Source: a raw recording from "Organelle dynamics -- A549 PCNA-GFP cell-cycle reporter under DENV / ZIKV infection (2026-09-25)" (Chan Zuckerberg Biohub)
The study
Live A549 human lung adenocarcinoma cells, endogenously tagged with PCNA-GFP, were left uninfected or infected with dengue or Zika virus at MOI 5 (70,000 cells seeded per well) and imaged in 3D on a combined label-free and light-sheet microscope. The collection pairs a cell-cycle reporter with label-free images across 33 fields per condition.

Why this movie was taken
It is one field of the dengue well (C3), not chosen for what it shows. Left panel: PCNA-GFP fluorescence (white), a reporter of DNA replication foci in S phase. Right panel: label-free phase of the same field, a single plane. No channel reports which cells are infected. 91 frames, 30 min apart, 3 h to 48 h after infection; virus was added before filming began. 0.227 µm per pixel. The fluorescence is a projection that may not span the cells' whole depth, reduced in size, shown at fixed contrast with gamma 0.55; the brightest parts can saturate. Bleaching, drift and focus are uncorrected. Fields of one well may overlap, so they are not independent replicates. Uninfected (C2) and Zika (C4) wells were filmed with the same layout and timing.

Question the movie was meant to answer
How do PCNA signal, cell-cycle progression and cell shape behave over time in a dengue-exposed culture?

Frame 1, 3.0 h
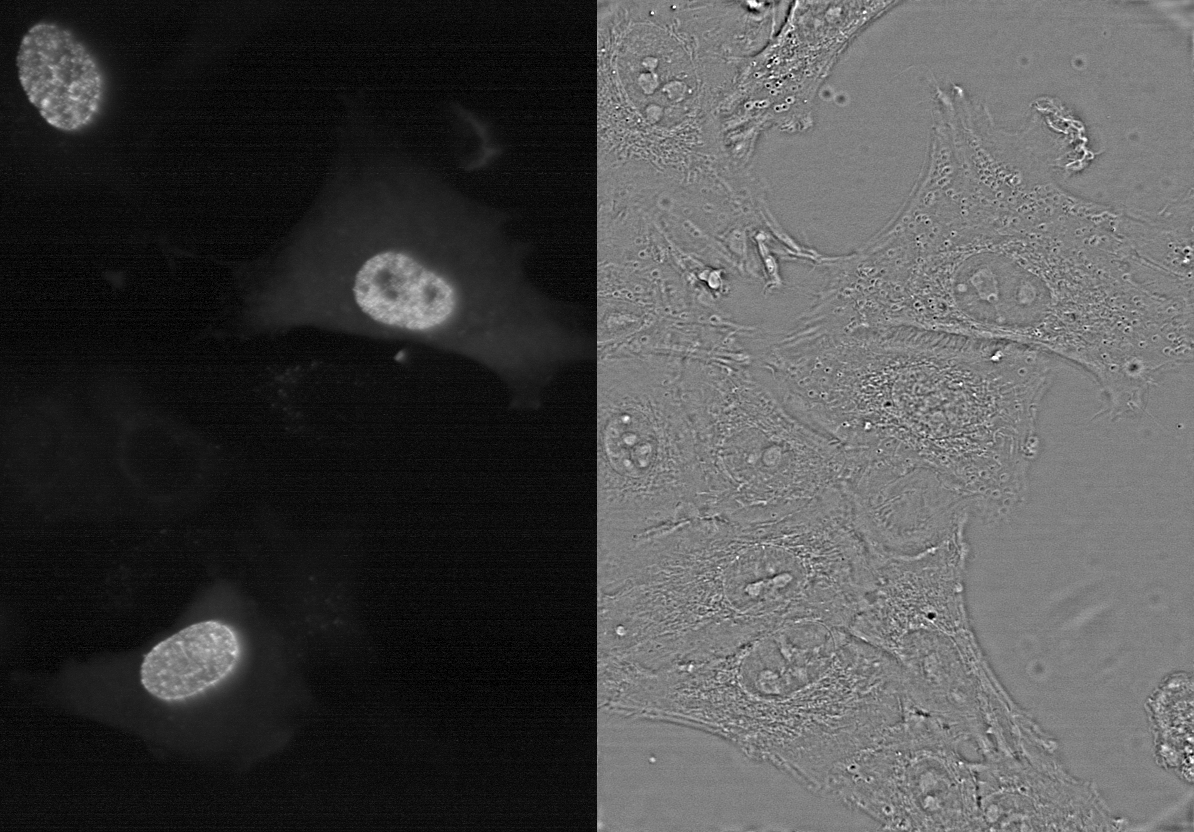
PCNA is the sliding clamp that rings DNA and holds polymerases at replication forks. In G1 and G2 it is usually spread through the nucleoplasm. In S phase it gathers into foci, fine and numerous early, perinuclear and perinucleolar in mid S, and fewer and larger late. Dengue virus, by contrast, copies its RNA on remodelled ER membranes in the cytoplasm, so any effect on PCNA would be indirect, through host signalling, stress or cell-cycle control. The movie asks whether these epithelial cells keep cycling and hold their shape during exposure.

At 3 h the A549 cells are spread and adherent, forming a loose sheet beside open substrate, with clear nucleoli and granular cytoplasm; one rounded cell sits apart. Only three nuclei hold strong PCNA-GFP. The uppermost has discrete puncta and a few larger clumps, consistent with mid-to-late S phase. The lowest has fine granules and a brighter rim, probably S phase too. The central nucleus is mottled and excludes PCNA from two nucleoli matched in phase, so its stage is uncertain. Neighbours are nearly dark, perhaps because they are quiescent or in G1 with little PCNA, or carry no tagged allele. Nothing here identifies an infected cell, and at this hour virus would probably still be entering or beginning translation.

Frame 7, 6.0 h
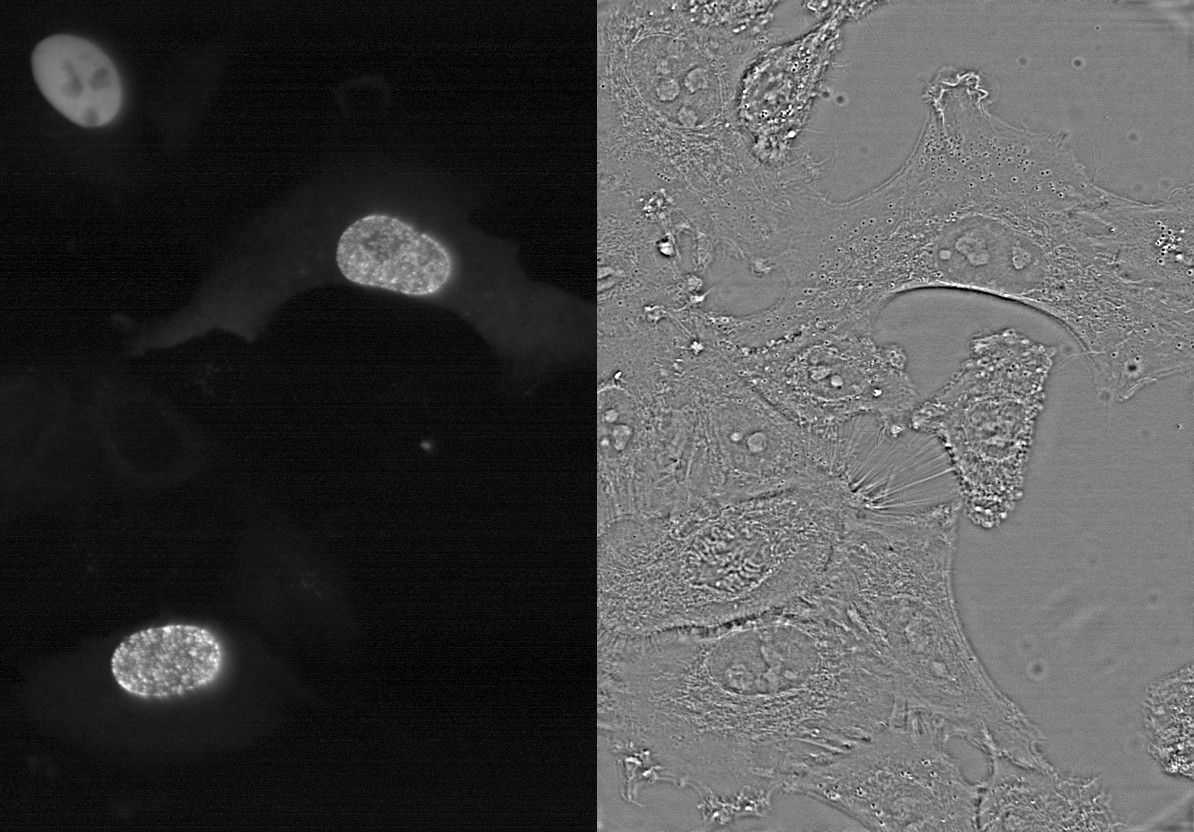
DNA replication finishes in one cell and advances in two others. In the uppermost nucleus, PCNA gathers into fewer, coarser foci through 4.5 h, thins at 5.0 h and is smooth outside the nucleoli by 5.5 h: late S gives way to G2 as the clamp is unloaded from finished forks. The lowest nucleus sharpens into brighter puncta, and the central one changes from mottled to punctate with a brighter rim, so it was probably in early S and both are moving toward mid S.

A PCNA-dark cell below the central one divides: it is furrowed at 3.5 h, and its daughters respread by 4.0 h, joined by a bridge that persists to 5.5 h. By 6.0 h another dark cell has thread-like chromatin and no clear nucleoli, consistent with prophase. This corrects my first note: darkness does not mean quiescence, and these cells probably lack detectable tag. Cycling shows no obvious block so far, though infection status remains unknown.

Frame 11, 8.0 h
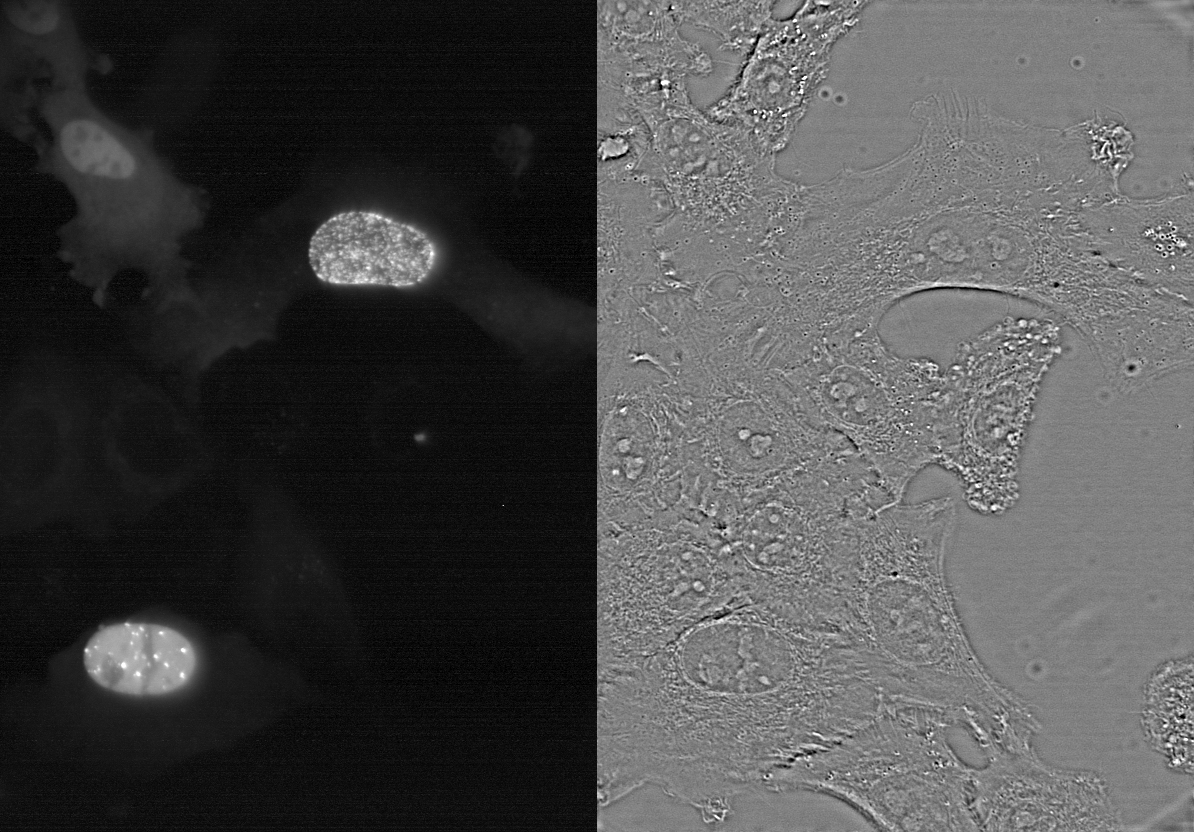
Two cells divide while two others move further through S phase. The PCNA-dark cell I read as prophase confirms that reading: by 6.5 h it is a rounded daughter pair held by retraction fibres, and both daughters are flat by 7.0 h. The uppermost G2 cell loses its PCNA-free nucleolar areas by 6.5 h, consistent with nucleolar disassembly before mitosis, and is furrowed at 7.0 h with PCNA spread through both lobes. By 7.5 h a daughter is blebbing and respreading with a re-formed nucleus; at 8.0 h that nucleus is smooth, with nucleoli again. Its cytoplasm still holds PCNA, probably released at envelope breakdown and only partly re-imported. Only about 1.5–2 h separate its loss of foci from furrowing, so G2 was not prolonged here.

In the lowest nucleus, PCNA coarsens into bright clumps through 7.5 h, then abruptly becomes mostly diffuse with a few spots, so the last late-replicating domains are probably finishing. The central nucleus gains dense, sharper puncta, still early to mid S.

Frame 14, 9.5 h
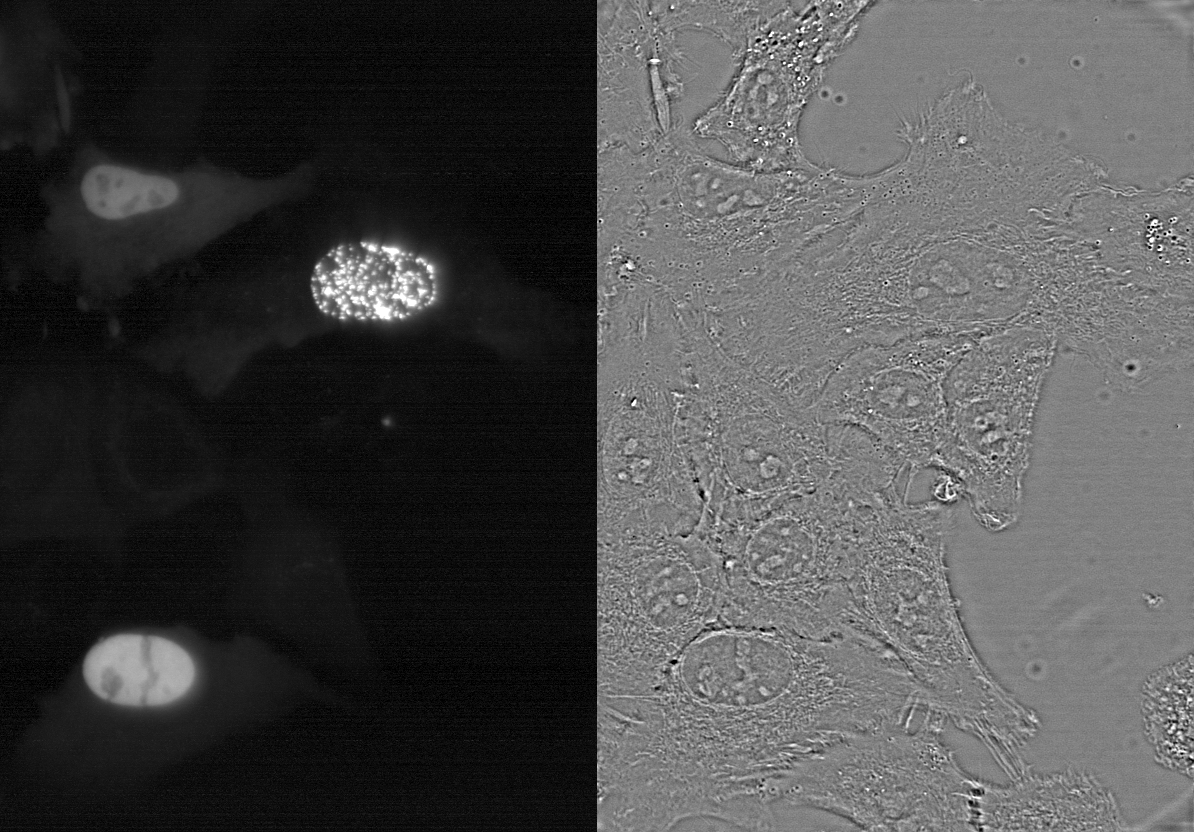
The three PCNA-tagged cells now occupy three cell-cycle stages. The lowest cell completes S phase: its last replication spots vanish by 8.5 h, and PCNA stays smooth through 9.5 h, as expected once the clamp is unloaded. Its PCNA-free nucleolar areas persist, so it is in G2 with no sign yet of mitotic entry.

The central cell moves into mid S. Its dense fine puncta change little until 8.5 h, then enlarge into bright, separated foci by 9.5 h, along the nuclear rim and in interior clusters, some perhaps perinucleolar. The nucleoplasm between them darkens, suggesting that more of the clamp is loaded on clustered forks; some foci may be saturated.

The daughter cell is in G1, with diffuse nuclear PCNA. Its cytoplasmic PCNA persists, so re-import is slow or incomplete. It extends a tapering protrusion toward the central cell as it respreads. Below the central cell, a refractile, PCNA-dark cell flattens and the adjoining gap closes, so adhesion and spreading remain active. No block in cycling is evident, though infection status is unknown.

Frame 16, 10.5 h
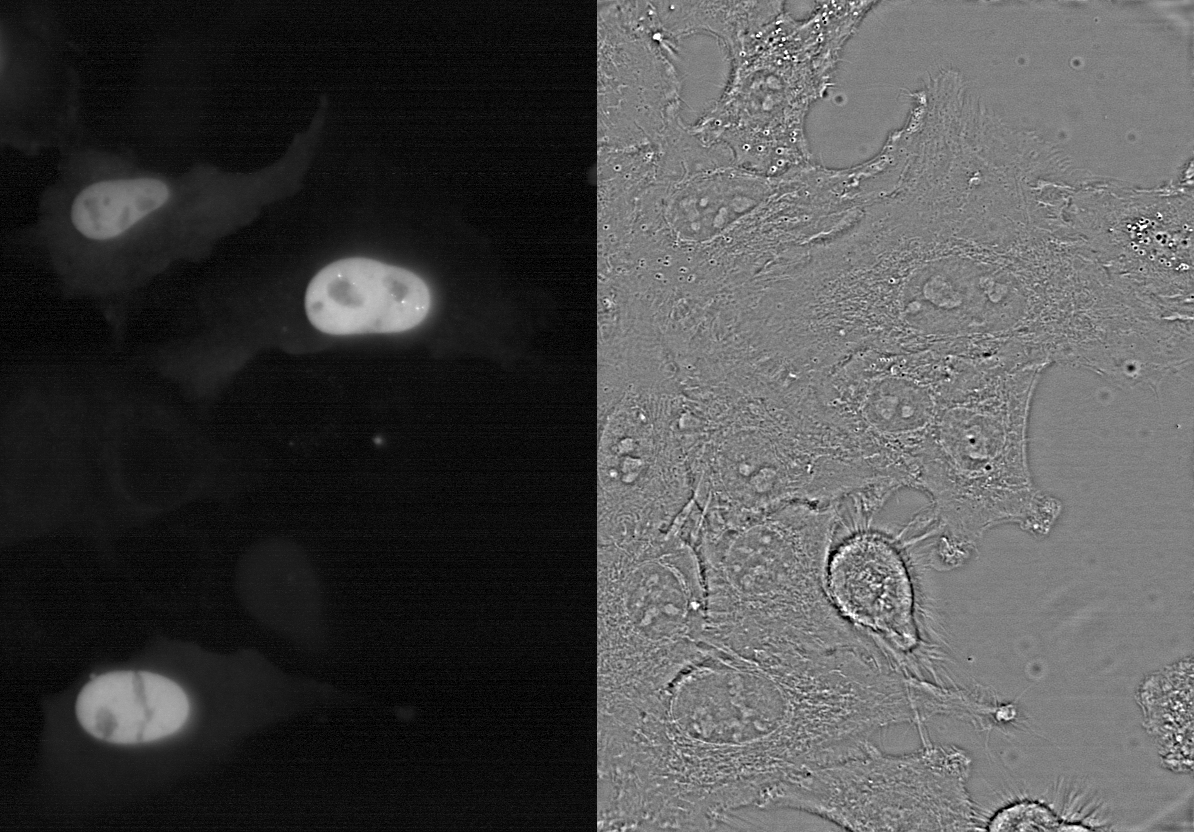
The central cell finishes DNA replication. At 10.0 h its PCNA foci are fewer and separate, many near the rim, while the nucleoplasm brightens; by 10.5 h PCNA is almost uniform outside the nucleoli, with only a few specks left. This is what clamp unloading from the last forks would produce, returning PCNA to the soluble pool. Such a rapid ending means the 9.5 h pattern was probably mid-to-late S rather than entry into mid S.

The lowest cell remains in G2, about 2 h after losing its foci, with nucleoli intact. Its G2 already outlasts the uppermost cell's, but one cell cannot show a virus-induced delay. The PCNA-free cleft across its nucleus persists and may be an envelope fold.

Between 10.0 and 10.5 h, a PCNA-dark cell at the sheet edge retracts into a teardrop on retraction fibres, and another rounds at the lower border. Mitotic rounding is likely, but without a visible metaphase plate or furrow, detachment or injury remains possible. The first cell's faint signal probably rises because it thickens.

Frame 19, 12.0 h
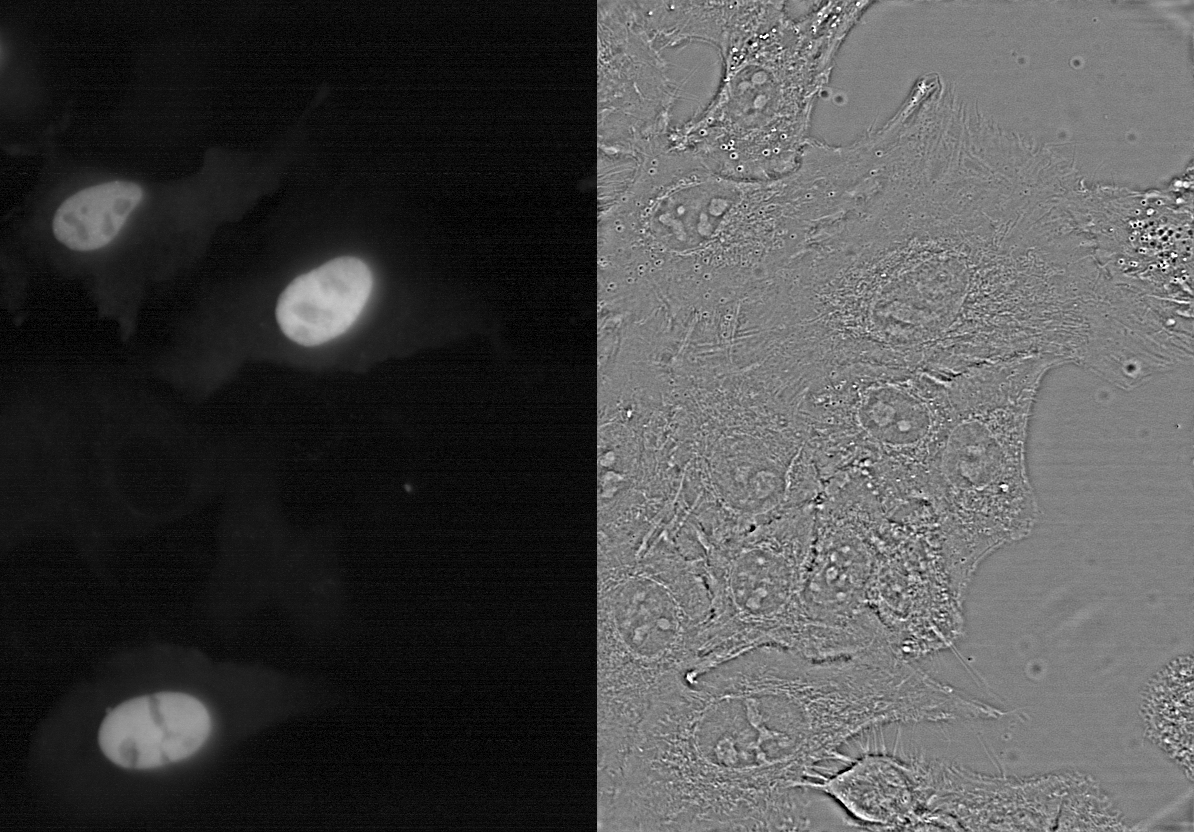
The teardrop cell at the sheet edge completes mitosis, which rules out the detachment or injury I had left open. By 11.0 h it is two blebbing lobes; by 11.5 h they are flattening, and by 12.0 h the daughters lie side by side, at least one with clear nucleoli. Its faint signal fades as they flatten, supporting cell thickness as the cause of the earlier rise.

The central cell loses its last PCNA specks between 11.0 and 11.5 h, entering G2. By 12.0 h its nucleus is more compact and turned, and its nucleoli blur in both channels. Early nucleolar disassembly before mitosis is possible, but rotation or focus could do this too.

The lowest cell stays in G2 about 3.5 h after losing its foci, nucleoli intact. Its PCNA-free cleft now matches an elongated structure in phase, so it may be nucleolar rather than an envelope fold. The uppermost daughter remains in G1, without foci and with prominent nucleoli. At the lower border, the cell that had rounded is flat again by 11.0 h, and a nearby cell contracts on retraction fibres at 11.5–12.0 h. Both probably reflect mitosis, but neither shows a metaphase plate or furrow.

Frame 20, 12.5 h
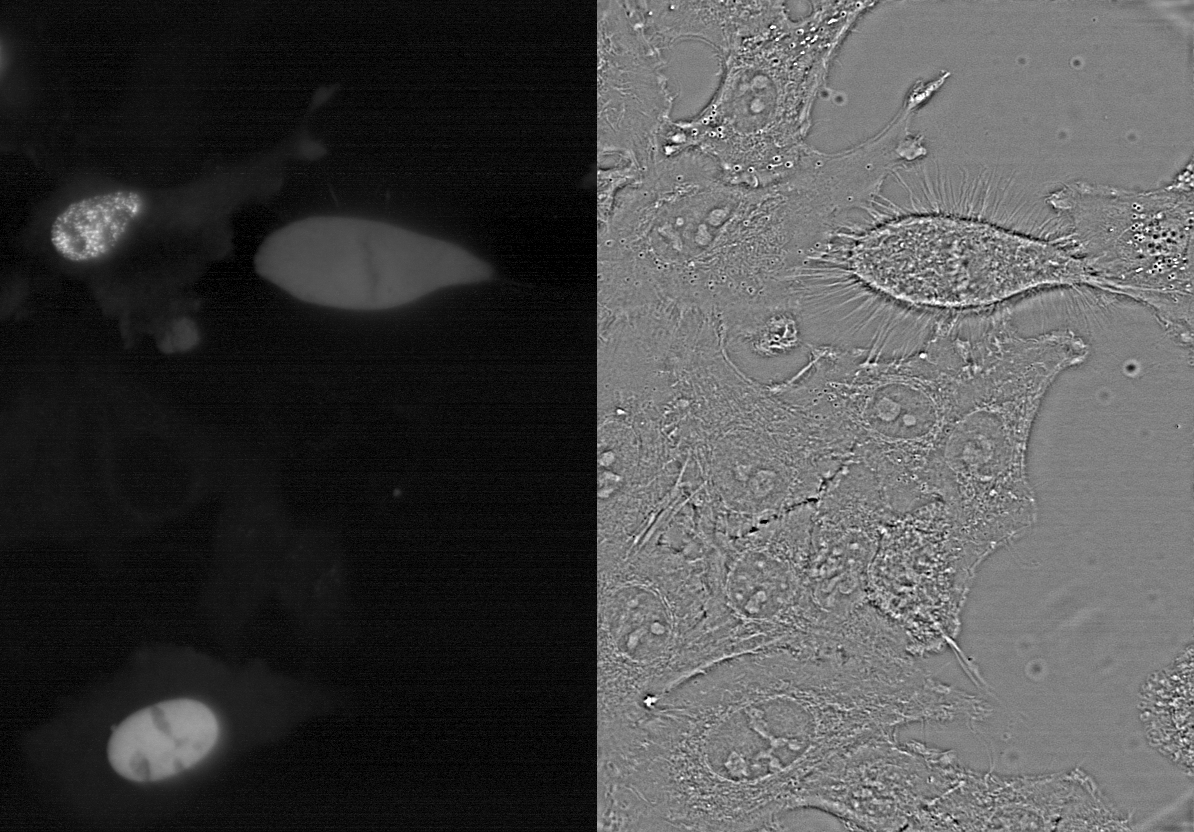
The central cell enters mitosis and reaches metaphase. Its envelope has broken down, releasing the nuclear PCNA pool, now diluted evenly through the whole cell. A thin PCNA-poor bar crosses the cell, as expected of condensed chromosomes on a metaphase plate seen edge-on. The plate lies across the long axis, so the spindle probably runs along it. The body retracts into a thick spindle shape, still anchored by retraction fibres. The nucleolar blurring at 12.0 h was therefore probably prophase, and G2 lasted only about 1–2 h.

The uppermost daughter starts DNA replication: diffuse PCNA becomes many fine foci outside its nucleoli, the early S pattern. About 5–5.5 h after its mother's furrow, this is a short G1, with no sign of a G1/S block in this cell.

The lowest cell remains in G2, about 4 h after losing its foci. The cell contracted at the lower border at 12.0 h has flattened; whether it divided is unclear.

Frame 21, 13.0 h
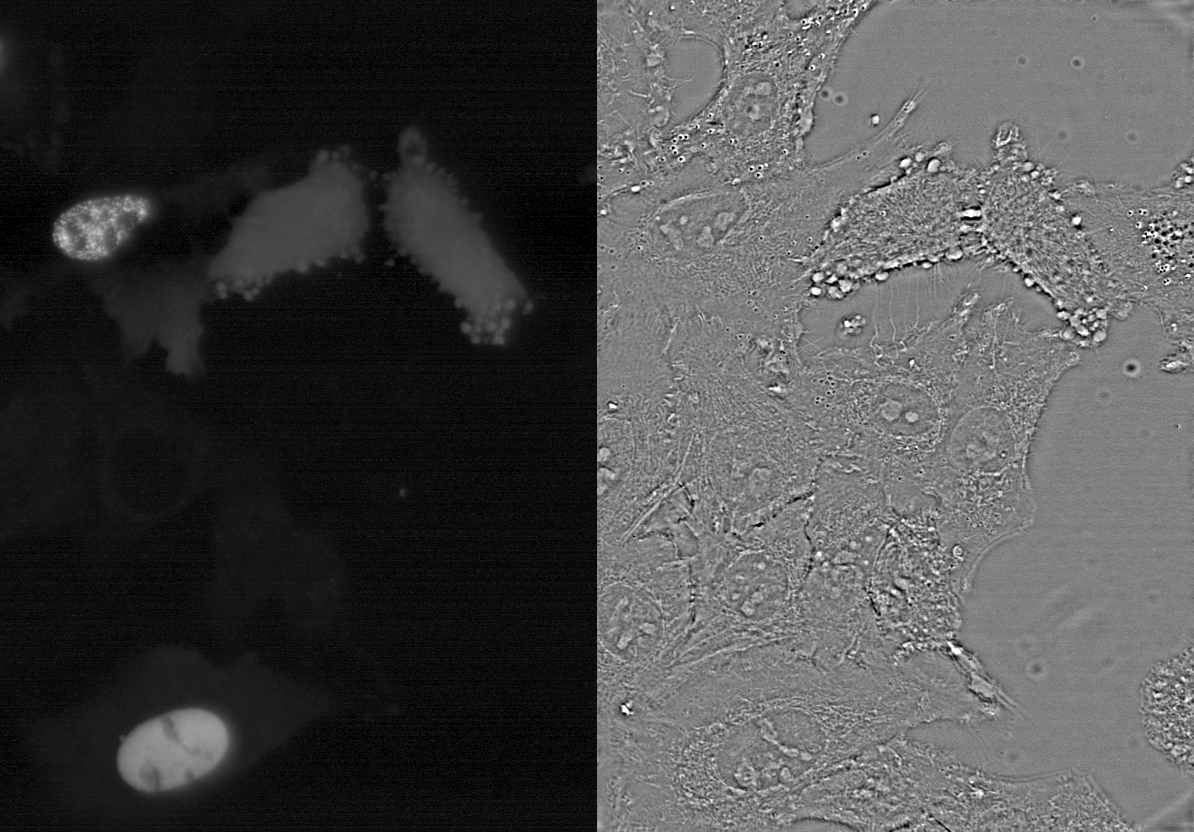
The central cell completes chromosome segregation and furrows into two daughters within one 30 min interval, so its metaphase was not held up by the spindle checkpoint. The daughters lie on either side of the former plate, which confirms a spindle along the long axis. A PCNA-poor gap separates them, while phase still shows short, dense links across it, possibly including the midbody, so abscission is probably incomplete. Blebs crowd their outer ends and edges, where contractile cortex probably detaches briefly from the membrane as the cells respread; apoptosis is unlikely given this sequence and the similar blebbing in earlier divisions. PCNA remains even throughout each daughter, with no nuclear accumulation yet, so import-competent nuclei have probably not re-formed. The dimmer signal fits flattening and needs no PCNA loss.

The uppermost daughter keeps its fine foci, confirming S phase, and its long protrusion toward the gap thins or retracts while its lower edge spreads. The lowest cell remains in G2, about 4.5 h after losing its foci, with nucleoli intact.

